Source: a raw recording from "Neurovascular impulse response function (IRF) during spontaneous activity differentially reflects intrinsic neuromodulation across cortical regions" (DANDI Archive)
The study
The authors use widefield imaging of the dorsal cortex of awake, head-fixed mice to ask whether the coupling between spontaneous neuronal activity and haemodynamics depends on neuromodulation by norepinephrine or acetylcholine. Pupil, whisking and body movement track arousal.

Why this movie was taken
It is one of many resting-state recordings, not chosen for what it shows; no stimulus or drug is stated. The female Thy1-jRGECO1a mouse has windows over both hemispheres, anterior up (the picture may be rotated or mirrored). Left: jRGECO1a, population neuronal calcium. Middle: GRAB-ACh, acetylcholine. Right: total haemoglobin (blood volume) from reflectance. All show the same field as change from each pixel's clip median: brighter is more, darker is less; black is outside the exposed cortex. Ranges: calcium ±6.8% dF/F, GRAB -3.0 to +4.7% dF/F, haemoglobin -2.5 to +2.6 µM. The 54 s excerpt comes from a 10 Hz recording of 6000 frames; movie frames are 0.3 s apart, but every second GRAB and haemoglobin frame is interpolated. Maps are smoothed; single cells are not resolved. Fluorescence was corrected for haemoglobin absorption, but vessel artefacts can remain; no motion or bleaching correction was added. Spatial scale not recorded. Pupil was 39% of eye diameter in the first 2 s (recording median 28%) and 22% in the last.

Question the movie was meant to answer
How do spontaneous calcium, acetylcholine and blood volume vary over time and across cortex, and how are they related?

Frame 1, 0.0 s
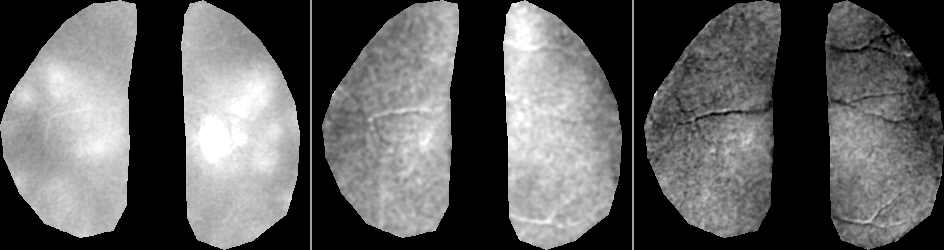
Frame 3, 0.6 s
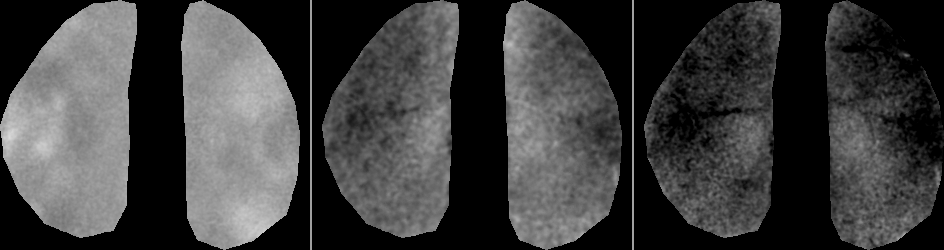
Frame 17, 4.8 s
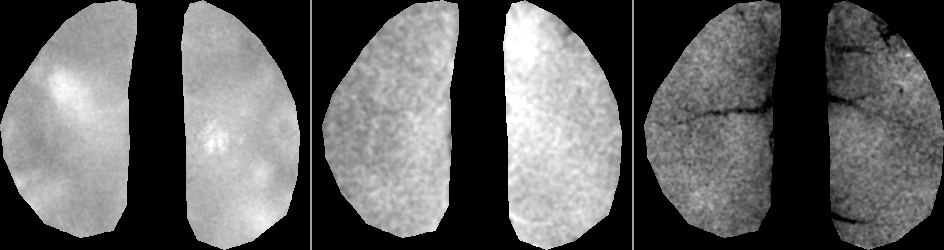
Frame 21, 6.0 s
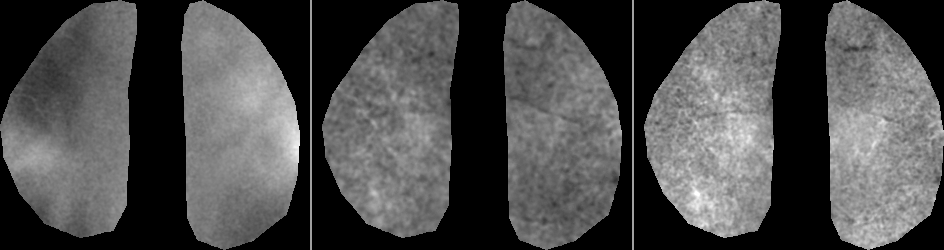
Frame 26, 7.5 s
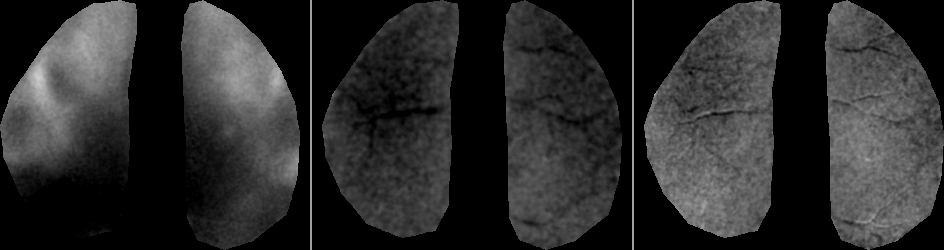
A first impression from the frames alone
Medial posterior cortex looks like a low-gain vascular compartment that reverses contrast with the rest of cortex. Seen: when blood volume is low over the field (0.0, 0.6 s), this territory is the relatively high part. When blood volume is high elsewhere (26.1, 39.0, 39.9, 44.7-46.2, 49.2 s), the same territory is relatively low, with a fairly sharp, near-mirror border. Calcium there is not weak: it fires strongly at 0.0, 20.7, 41.7 and 45.6 s and falls silent at 7.5, 15.3 and 26.1 s. Inference: one territory that swings less than its neighbours would explain both contrasts better than separate local events. Regional vascular reactivity, a different arterial supply or weaker neurovascular gain could cause it. This would also explain why the 20.7 s medial burst had no matching medial gain, and it weakens the reading of the 45.0 s central low as delayed withdrawal of dilation. Exception: at 6.0 s this territory is high along with the field.

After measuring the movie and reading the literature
Back of cortex fills less in one clip
In one of four two-hemisphere clips the inner rear part of the mouse cortex changed its blood volume only about 60% as much as the front and sides, but in two other clips of the same mouse it changed about as much or more, so it is not a fixed low-response vascular zone.

Against the reading first: a fixed low-gain compartment should persist in the same mouse, and it does not. The low swing is present in 1 of 4 bilateral clips and in 0 of 2 other clips of this animal.

In the main clip itself the observation is real. With vessels masked and only measured frames used, medial posterior total haemoglobin swings about 60% as much as anterior and lateral cortex (0.60, CI 0.54-0.73), on both sides and in both halves, and motion-like frames do not cause it. Calcium there is not weak. The reader's contrast reversal (r=-0.80) is partly arithmetic, and true opposite signs occur in only 4 of 38 frames, so most of it is relative brightness. The low area is broader than described: posterior-lateral cortex is as low or lower on the left, and a clear lateral border is mainly on the right. The 20.7 s burst did have a medial blood-volume rise.

A single gain does not fit this clip: the slow slope on the field is about zero (-0.03, CI -0.19 to 0.19) and the fast slope 0.59. Slow slopes in the other three clips are too uncertain to claim a change of sign. Lower fast gain remains possible: its confidence interval lies below 1 in 3 of 4 clips, and local coupling in this clip is weaker medially than anteriorly. In the other two clips of this mouse the medial coupling is the stronger.

The medial-minus-field contrast rises with pupil in 3 of 3 clips of Thy1_211 (r 0.75, 0.86, 0.88) and not in Thy1_207 (-0.11). In this clip the pupil mostly declines, and detrended r is only 0.33, so a 54 s excerpt could mistake one slow trend for a regional property. Calcium alone fails to predict the contrast here but succeeds in the other 3 clips.

Inference: medial posterior cortex largely lacks a slow component shared by anterior and lateral cortex, and its share varies with state. The cause is untested. Norepinephrine was not recorded here, and the one blockade clip still shows a regional pupil pattern. Retrosplenial identity is unproven; medial somatosensory or parietal cortex is as plausible.

The nearest print is PMC11209646, with positive pupil-haemodynamic correlation in medial somatosensory and posterior parietal cortex and negative in frontal cortex. PMC11792086 reports weaker, slower retrosplenial coupling. The source title announces regional differences; the paper was not found. What is left as new is small and rests on one mouse.

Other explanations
1. Fixed lower vascular gain, arterial supply or vessel density (about 0.25 as main cause). For: fast-slope CI wholly below 1 in 3 of 4 clips; HbT-SD/Ca-SD relative to anterior+lateral about 0.51-0.81 in 4 of 4 (inferred); opposite signs are rare (4 of 38). Against: HbT amplitude equals or exceeds the field in 2 of 2 other clips of this mouse; slow and fast slopes differ in the main clip; dF/F depends on expression; local fast Ca-to-HbT slope in the medial ROIs (0.16-0.21 uM/%) exceeds anterior and lateral ROIs in 754 and 758. In the main clip it is 0.15/0.09 against anterior 0.23/0.22, which favours this rival.

2. Local calcium alone (about 0.10). For: HbT difference follows calcium difference at 0.9-1.5 s in 4 of 4 bilateral clips (r 0.44-0.76); calcium predicts contrast in 3 of 4 (cv R2 0.46-0.56). Against: cv R2 -0.07 in the main clip.

3. Motion or vessel artefact (about 0.06). Midline vessels darken at f17, 47, 71, 131, but masking vessels and dropping such frames leaves the ratio at 0.59.

4. Processing (about 0.04). Clip-median subtraction moves baselines but not SD or slope; smoothing is uniform; saturation is at most 0.25% at either end. The 54 s excerpt matters more: it contains a single pupil decline, so it could make a slow regional difference look like a fixed property. Averaging two ROIs hides left-right differences. The authors' own HbT conversion cannot be checked here.

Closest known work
Nearest: PMC11209646 (Meyer-Baese 2024; relevant passages read). Same: in awake mice haemodynamics correlate positively with pupil in medial somatosensory/limb and posterior parietal areas and negatively in medial frontal cortex, in a pattern that differs from neural activity. Differs: voltage sensor, five mice, 65 trials, no claim of a low-swing territory.

PMC11792086 (results and discussion passages read). Same: resting neurovascular coupling differs by region; retrosplenial slower with less HbO influx, attributed to medial supply. Differs: motor cortex is also low there, whereas anterior cortex swings most here; event averages.

PMC4922613 (passages read). Global haemodynamic component scaled by a spatial map plus a local part, global part correlated with pupil; visual cortex focus.

PMC10592480 (passages read). Thy1-jRGECO1a/HbT mapping; says regional HRF consistency was not comprehensively evaluated.

Left as new: only that, in one mouse, the medial posterior share of the field's blood-volume swing changed from 0.60 to 1.32 between clips.

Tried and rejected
- Contrast-field correlation as evidence: partly built in; replaced by slopes and SD ratios.
- First-seconds leverage: dropping 3.6 or 7.2 s changes little.
- Motion-like frames: ratio stays 0.59.
- Sharp medial-only compartment: low slope spans posterior-lateral cortex too.
- Fixed compartment: absent in 2 of 2 other clips of the mouse.
- My own earlier claim that the slow slope changes sign between clips: withdrawn, CIs overlap zero.
- 20.7 s burst without medial gain: a +0.5 to +0.7 uM rise is present.
- Calcium as sole driver in the main clip: cv R2 -0.07.
- A cross-session pixel-map correlation failed on array size and was not rerun; matched ROIs were used.
- Not possible: Allen alignment, 6000-frame regression.

